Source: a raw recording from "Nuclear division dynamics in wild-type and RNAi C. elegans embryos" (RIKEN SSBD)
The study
A collection of 3D time-lapse recordings of early C. elegans embryos, either wild type or with one gene silenced by RNAi, made to measure nuclear division dynamics. This is one recording of many and was not chosen for what it shows, so it may be uneventful.

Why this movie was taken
It is one of the untreated wild-type (N2) recordings. Imaging is label-free DIC: there is no fluorescent marker, and contrast comes from optical differences within the specimen. The six panels are six focal planes of the same embryo, 3.5 µm apart, in reading order (top row left to right, then bottom row); they are not six embryos or time points. A nucleus can pass from one panel to the next, and one nucleus may be visible in more than one panel. Scale 0.158 µm per pixel. 180 frames, 40 s apart, from 0 to 119.3 min; time since fertilisation is not recorded. Anterior is not marked. Each frame was shrunk and divided by its median brightness, so overall brightness changes over time are not informative. Four frames are missing from this copy and appear black. Events shorter than 40 s or between planes may be missed.

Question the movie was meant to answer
In an untreated embryo, when and where do nuclei divide, and how do their number, size and position change over the recording?

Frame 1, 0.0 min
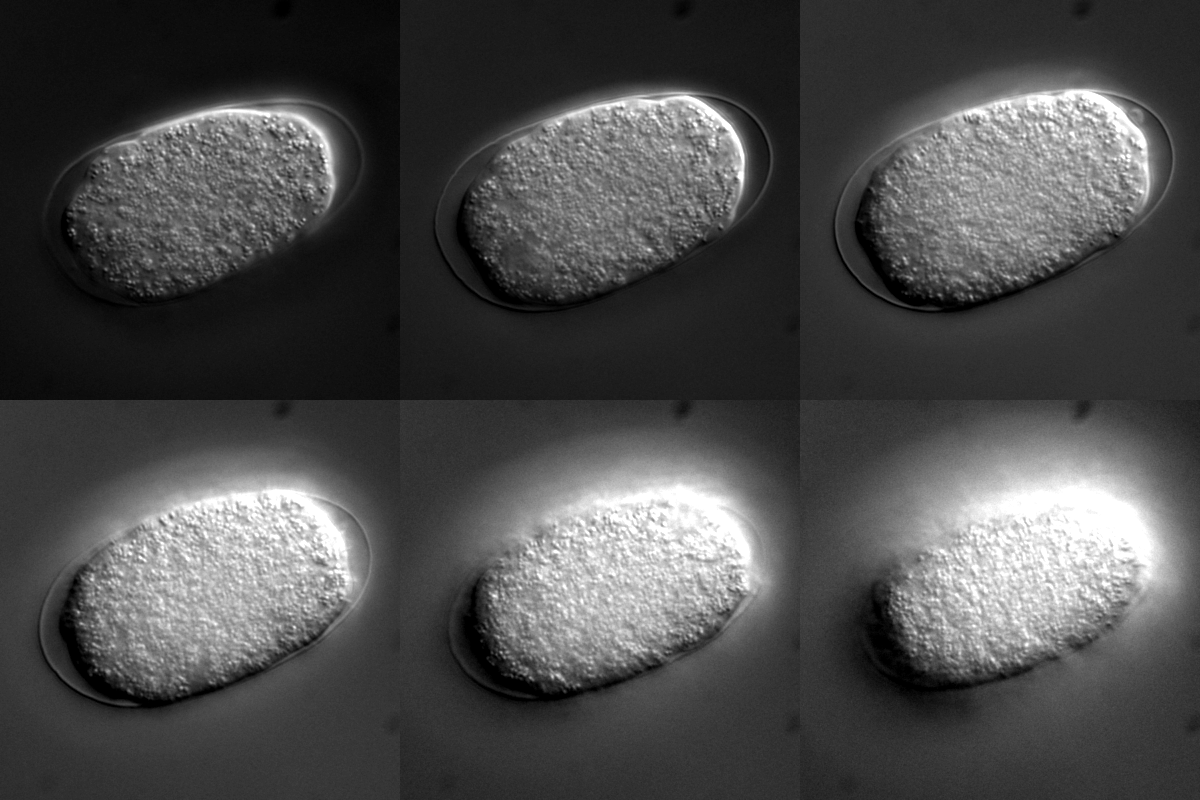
This is a single-cell C. elegans zygote inside its eggshell, apparently before its first division: no furrow or cell boundary crosses the cytoplasm at any of the six depths. Yolk and lipid granules pack the cytoplasm and give it its coarse DIC texture. Nuclei exclude these granules, so they should appear as smooth round discs, and spindles as smoother granule-poor zones.

In normal development, fertilisation triggers completion of the meiotic divisions, which discard chromosomes into polar bodies, usually at the future anterior. The sperm's centrosomes then help polarise the cortex through the PAR proteins. The two pronuclei grow and meet, and an off-centre spindle divides the zygote into a larger AB and a smaller P1. Their descendants divide at different, lineage-specific times, and this untreated recording provides a baseline for that timing and for nuclear number, size and position.

At present no distinct pronucleus is resolved. The zygote is therefore probably finishing meiosis or only starting to form pronuclei, although small ones could be hidden among granules or between planes. The embryo has drawn away from the shell at both ends, and a small body in one of these gaps is possibly a polar body. If so, that end is probably anterior, a guess the first division can test.

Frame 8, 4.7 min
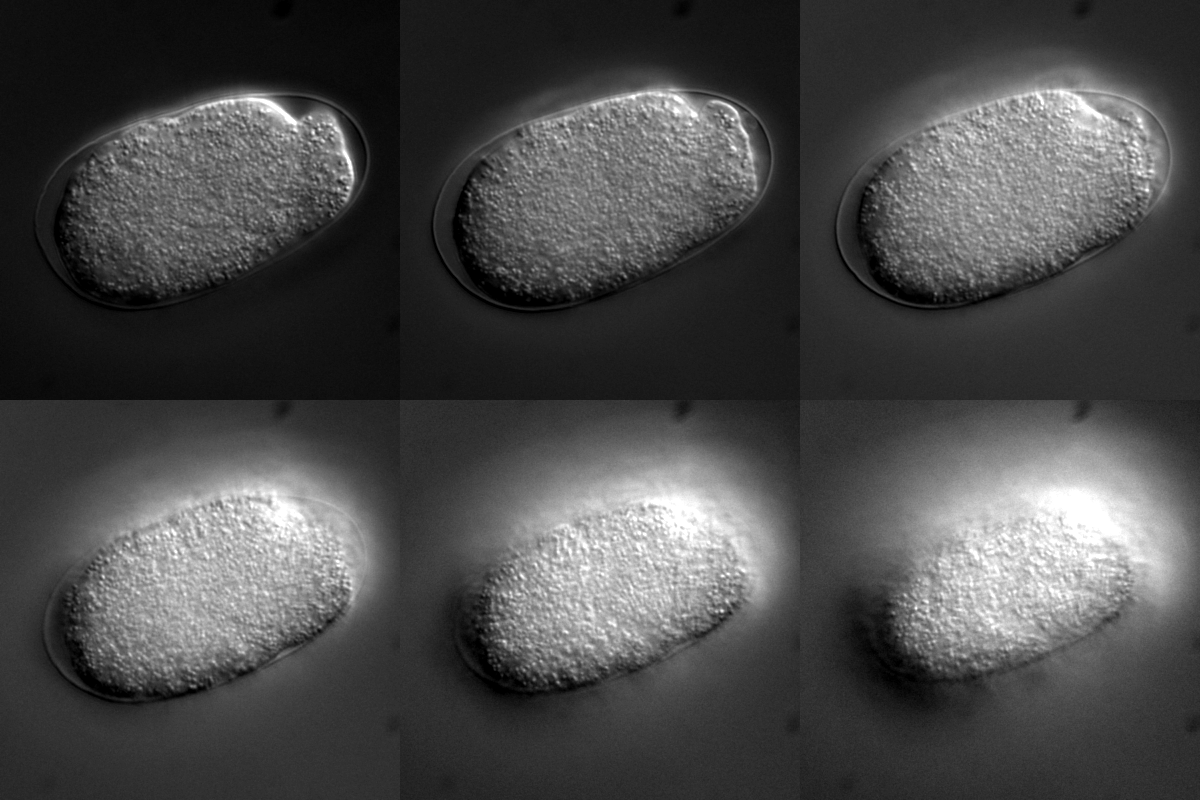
The zygote's cortex is now contracting locally. Its outline only undulated gently at first, but between about 3.3 and 4.7 min a shoulder near the putative anterior end buckled into a sharp notch, leaving a lobe of granular cytoplasm that bulges toward the shell. The indentation is clearest in the first three planes and affects one side only.

In other C. elegans zygotes, myosin II (NMY-2) pulling on cortical actin under RhoA control produces such ingressions, both around polar-body extrusion and during the ruffling that precedes polarity establishment. Either could explain this one. Contraction squeezes nearly incompressible cytoplasm, so neighbouring surface can bulge as the notch deepens. Cytokinesis is unlikely, since the notch lies close to one end and no spindle or daughter nuclei are visible.

The body seen earlier in the nearby gap is no longer distinct, so its identity as a polar body remains unconfirmed. With no clear pronucleus at any depth, late meiosis or early ruffling remains the likeliest stage.

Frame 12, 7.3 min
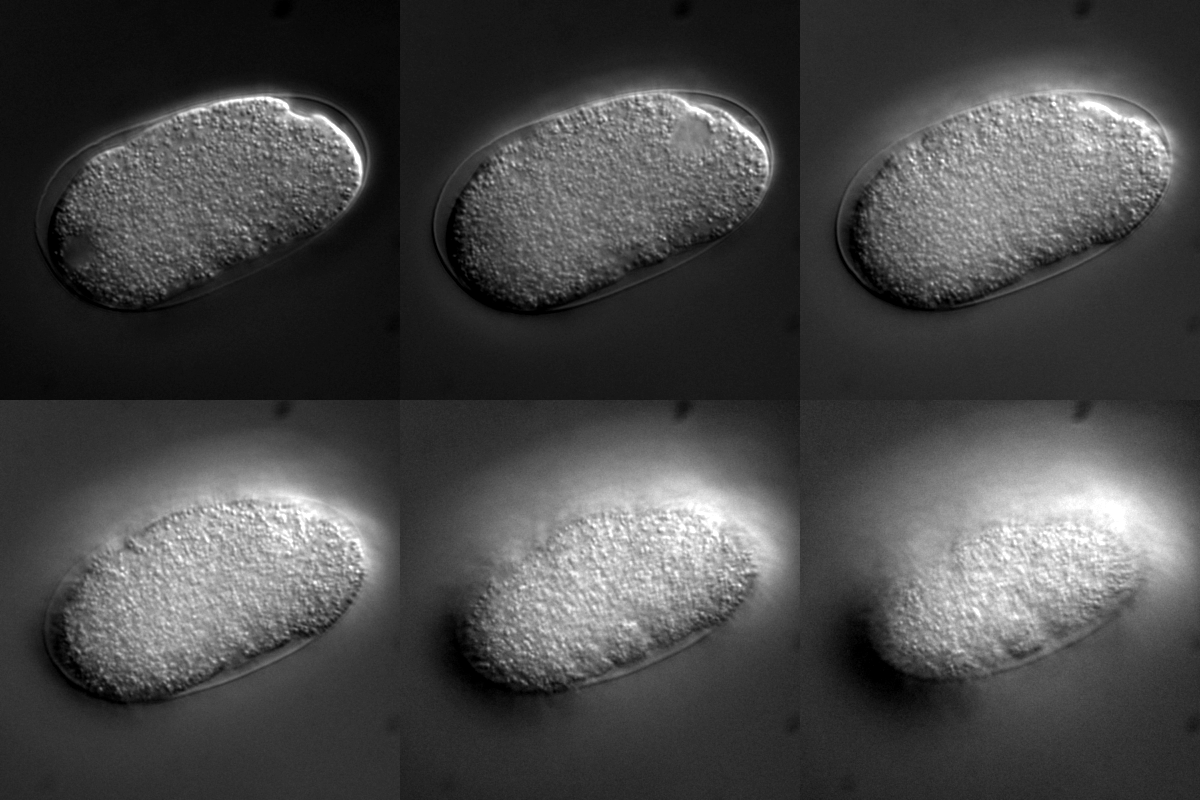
The zygote has probably left meiosis and is now forming its two pronuclei. A granule-free patch appears beneath the anterior notch at about 6.0 min and becomes a distinct disc in the second plane by 6.7 to 7.3 min. A smaller, fainter disc is visible near the opposite end in the first plane at 7.3 min. Nuclear envelopes re-form around decondensing chromatin and import protein, so each pronucleus swells and pushes granules aside.

The larger disc is probably the oocyte pronucleus and the smaller the sperm pronucleus. That would support the notched end as anterior, though DIC alone cannot identify parentage.

The notch itself shallows as its lobe rounds out toward the shell, while indentations appear along both flanks from about 5.3 min. This spread favours general actomyosin ruffling over a contraction confined to polar-body extrusion. In other zygotes the sperm centrosome quiets the nearby posterior cortex; here a smooth posterior domain is not yet clear. The pronuclei remain far apart.

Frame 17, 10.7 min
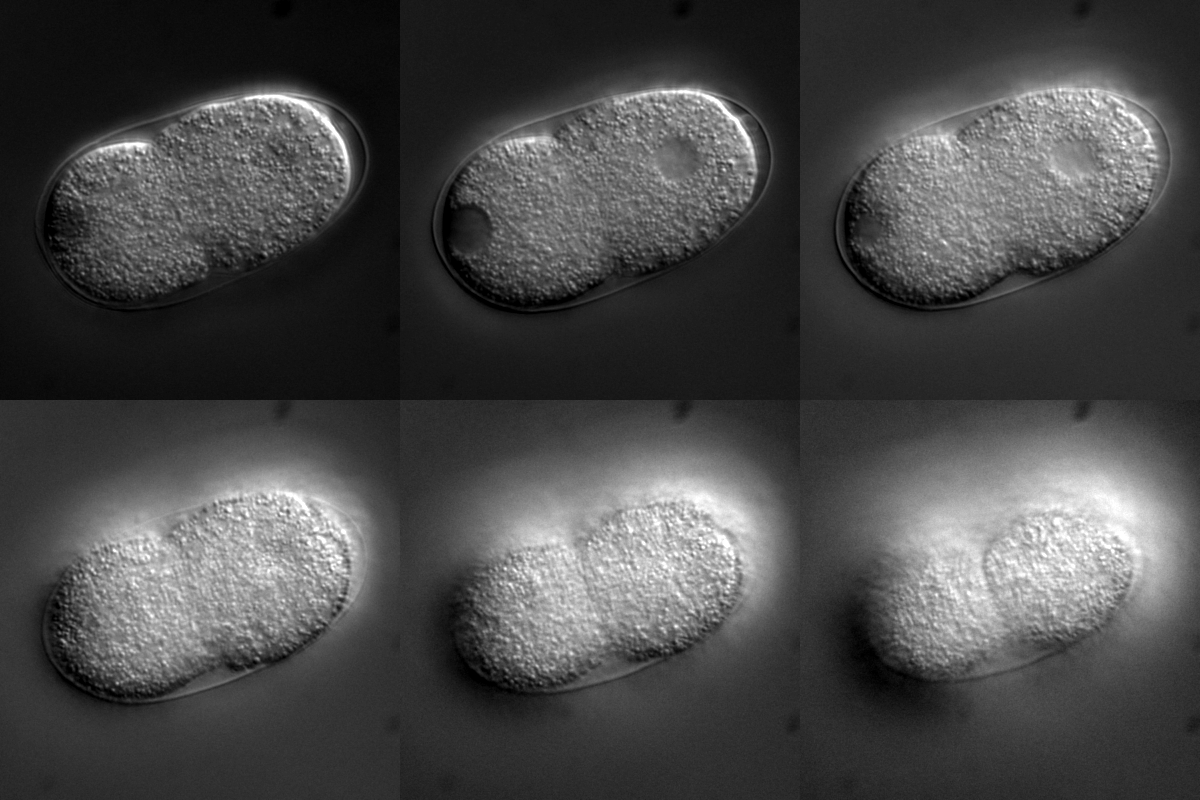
The zygote has polarised and is now forming a pseudocleavage furrow, a temporary constriction rather than cytokinesis. It begins on one flank at about 8.0 min, appears opposite by 9.3 to 10.0 min, and pinches both sides by 10.7 min. A line crosses the cell in the deepest planes, near its surface, but cytoplasm remains continuous in the first three planes. Two intact pronuclei still lie on opposite sides of it, so no spindle has formed.

In other zygotes, the sperm centrosome weakens contractility in the nearby cortex, actomyosin flows anteriorly, and the furrow forms where the contractile and relaxed cortex meet. Consistent with this, the posterior cortex smooths and comes to fill its end of the shell, while the anterior notch persists until 10.0 min and is gone by 10.7 min.

Both pronuclei have swollen to roughly 6 µm. The probable sperm pronucleus still hugs the posterior cortex, whereas the oocyte pronucleus has moved a few micrometres inward, probably starting its migration.

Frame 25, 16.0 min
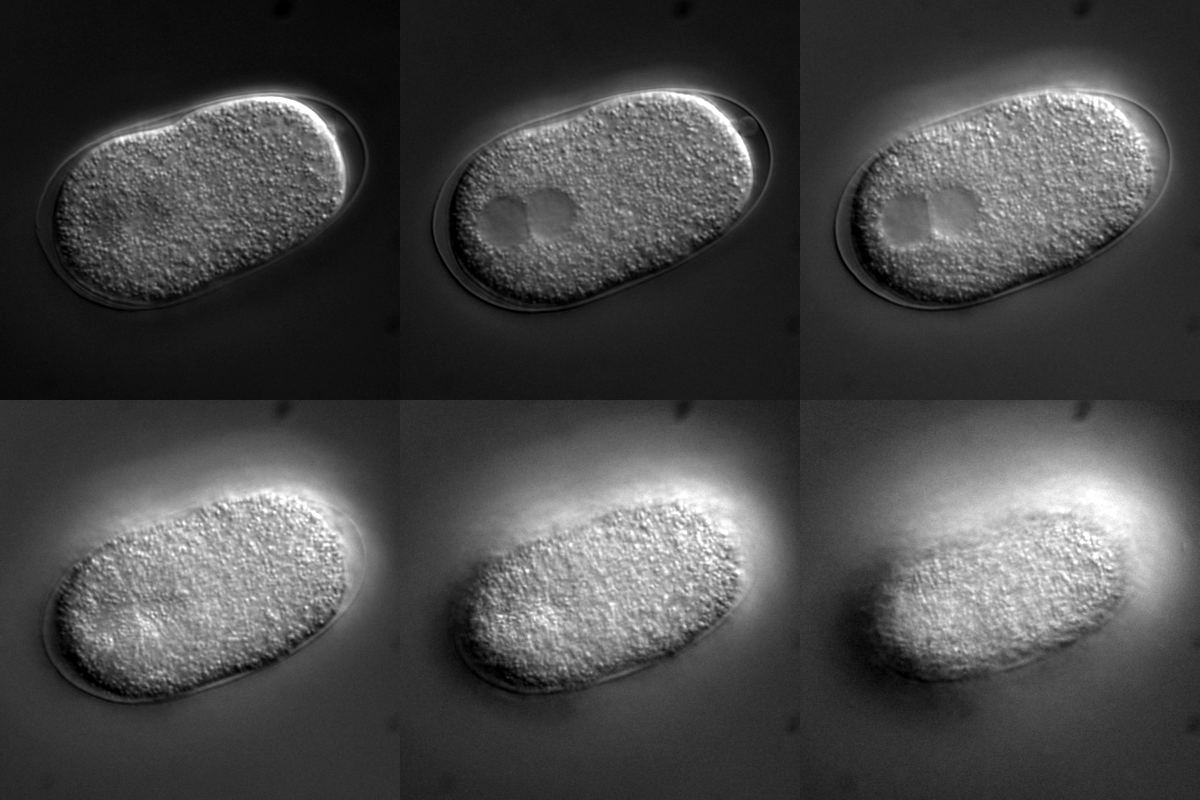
The zygote has brought its two pronuclei together. The oocyte pronucleus travels about 6 µm from 10.7 to 13.3 min, then roughly 14 µm from 14.0 to 15.3 min, when it abuts its partner well posterior of the cell's middle. The sperm pronucleus moves only about 5 to 6 µm inward from the posterior cortex. In other zygotes, dynein draws the oocyte pronucleus along microtubules from the sperm centrosomes; capture by that aster probably explains this late acceleration. Granules radiating around a spot beside the pronuclei in the fourth plane at 16.0 min may mark an aster.

The pseudocleavage furrow is still deep at 14.0 min but almost flat by 15.3 min, confirming that it was transient; cortical contractility has probably fallen. Both pronuclei, now about 7 µm across, remain smooth and separated by a clear boundary, so their envelopes look intact and mitosis has not visibly begun.

A small round body is again visible in the anterior gap, strengthening its identification as a polar body. Together with the posterior meeting, it supports the assigned axis.

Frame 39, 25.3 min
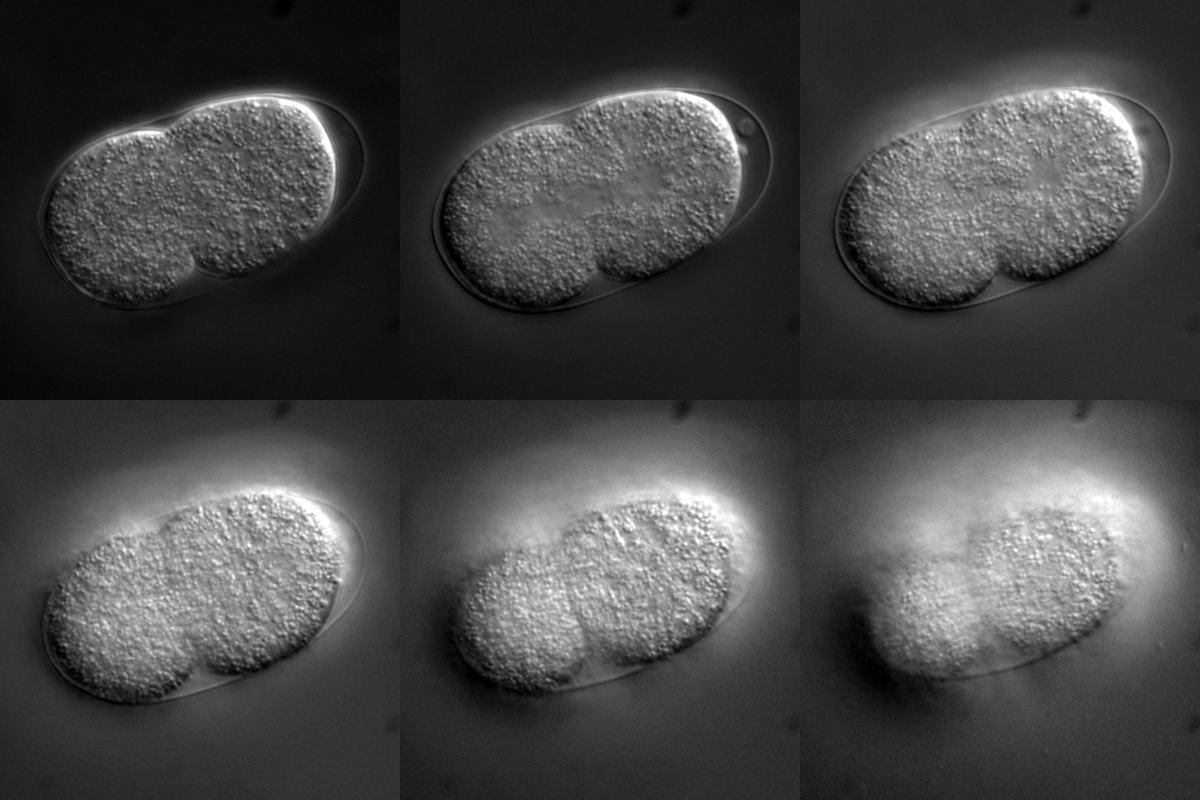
The zygote has completed most of its first mitosis and is now undergoing cytokinesis. The joined pronuclei move roughly 12 µm toward the cell centre by 19.3 min, in other zygotes through dynein-driven pulling on microtubules. They also turn: at 16.7 min they still lie one behind the other along the long axis, but by 17.3 min they overlap as a single disc about 8 µm across, stacked in depth, with granules radiating just anterior to it in the third plane. The centrosomes lie at the seam between the pronuclei in other zygotes, so this turn probably swings them into the long axis.

The complex shrinks and loses its smooth outline between 20.7 and 22.0 min, the likely period of envelope breakdown. A faint granule-poor spindle region replaces it and by 25.3 min extends along the long axis, with granules radiating around its anterior end, as the turn predicts.

Chromosome separation has probably occurred, but no daughter nuclei are visible. The furrow appears between 24.0 and 25.3 min and cuts both flanks. It lies slightly posterior of the middle, outlining a larger anterior cell, the future AB, and confirming the axis. In other zygotes, stronger posterior cortical pulling displaces the spindle this way. Cytoplasm still connects the halves in the first four planes, so division is incomplete.

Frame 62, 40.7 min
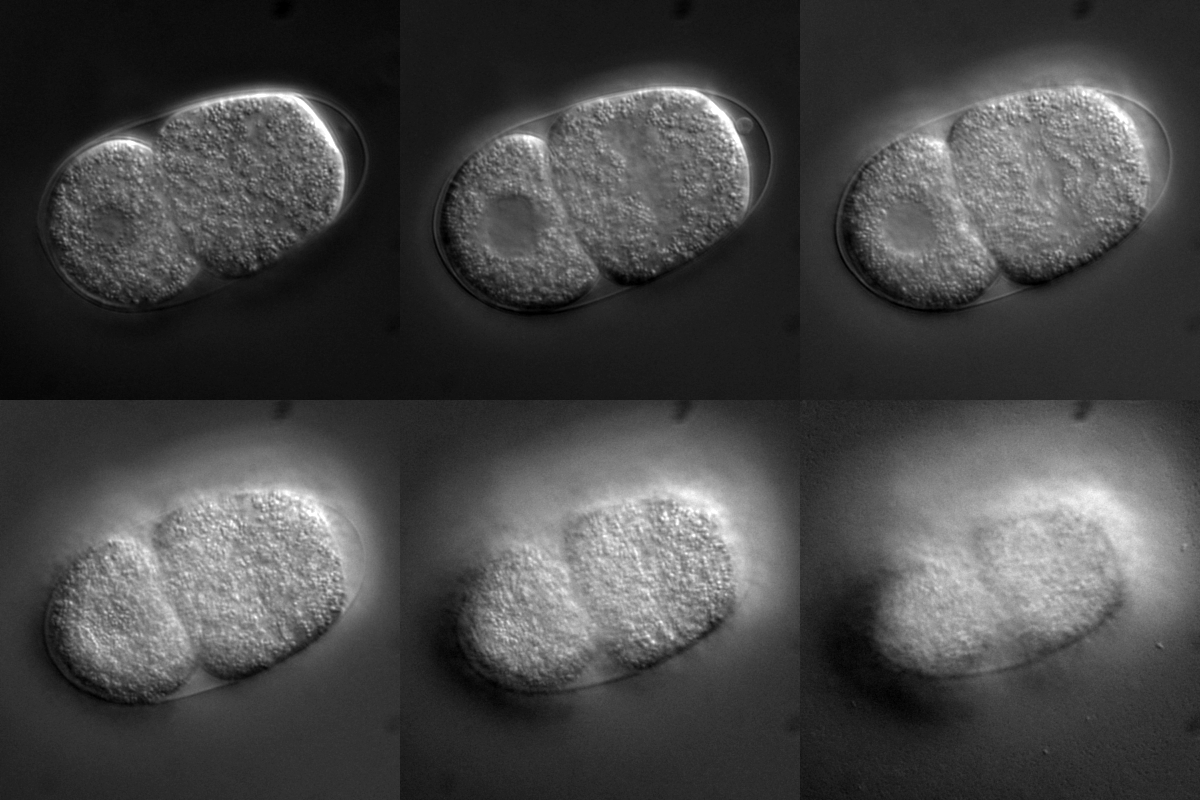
The two-cell embryo has entered its next round of mitosis, with AB ahead of P1. Cytokinesis finishes first: by 26.7 min a continuous boundary separates the cells, and by 27.3 min each holds a small re-forming nucleus, confirming that the chromosomes separated. Both nuclei swell in interphase, AB's reaching roughly 9 µm and P1's about 8 µm. AB's nucleus has a less even outline at 38.0 min and shrinks to a narrow transverse lens by 40.0 min, probably bracketing envelope breakdown. A granule-poor band runs across AB at 40.7 min, probably a transverse spindle; no furrow is visible.

P1's nucleus remains intact. It moves toward the posterior cortex by 33.3 min, then recentres between 35.3 and 40.7 min. In other embryos, cortical dynein pulls and rotates this nucleus with its centrosomes to set a lengthwise spindle, but rotation is not resolved here. P1's delay is expected: elsewhere, AB inherits more of the mitotic activators PLK-1 and CDC-25, and the DNA-replication checkpoint slows P1 more.

AB bulges into P1 at 35.3 to 38.0 min, probably reflecting a passing difference in cortical tension.

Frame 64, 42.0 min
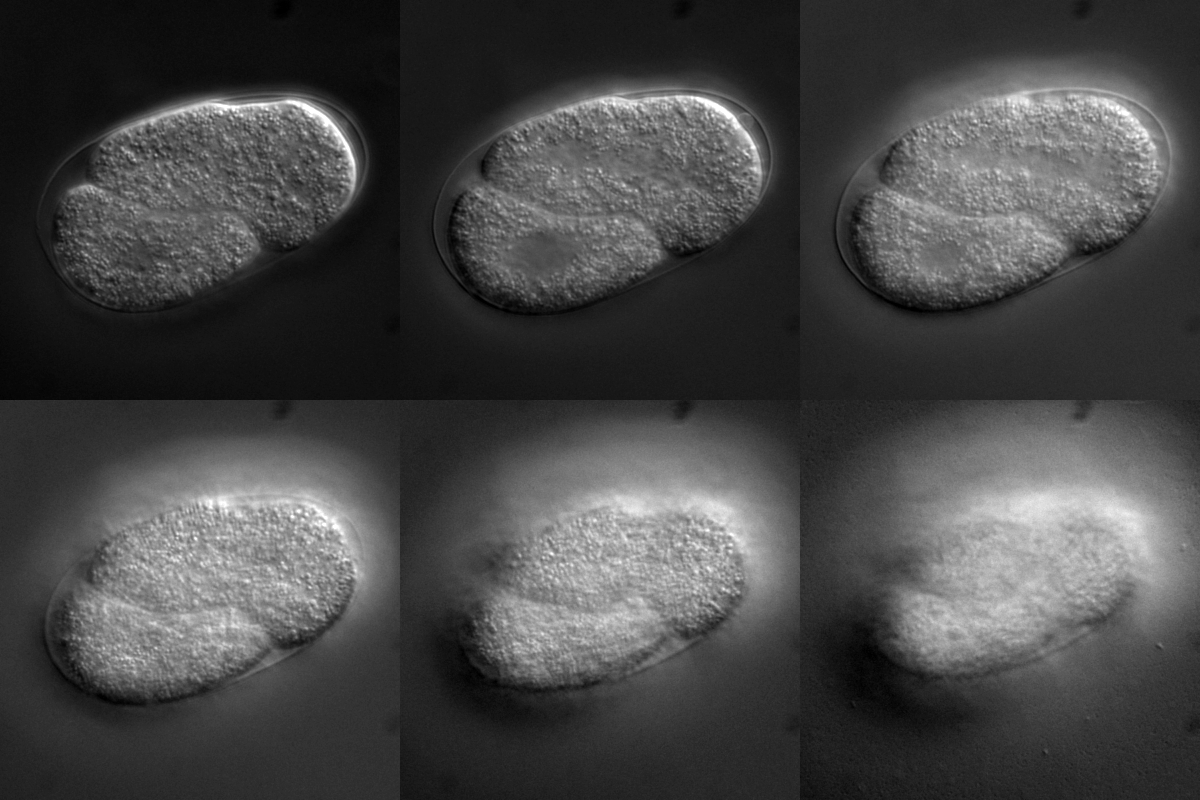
AB is probably in anaphase, and its elongating spindle is reshaping the whole embryo. AB stretches until it nearly fills the anterior shell, while its other end slides past P1 along one flank. P1 shifts toward the opposite flank, and the boundary between them swings from crosswise to strongly oblique. AB's granule-poor band, previously transverse, now runs nearly lengthwise in the second and third planes, which supports its identity as a spindle. Two explanations are known from other embryos: the lengthening spindle is too long for the shell's width and skews into the long axis, or counter-rotating actomyosin flows in AB's two halves twist the whole cell (PMC7394549). Confinement and flow could both act here, and DIC cannot separate them.

This tilt reveals the future dorsal-ventral axis: the posteriorly displaced AB daughter, ABp, should lie dorsally, with P1 on the ventral side. A shallow dent on AB's outer flank in the first plane may be an early cleavage furrow, but no boundary divides AB yet.

P1's nucleus has become smaller and less sharply outlined, so P1 is probably approaching or beginning envelope breakdown, still behind AB.

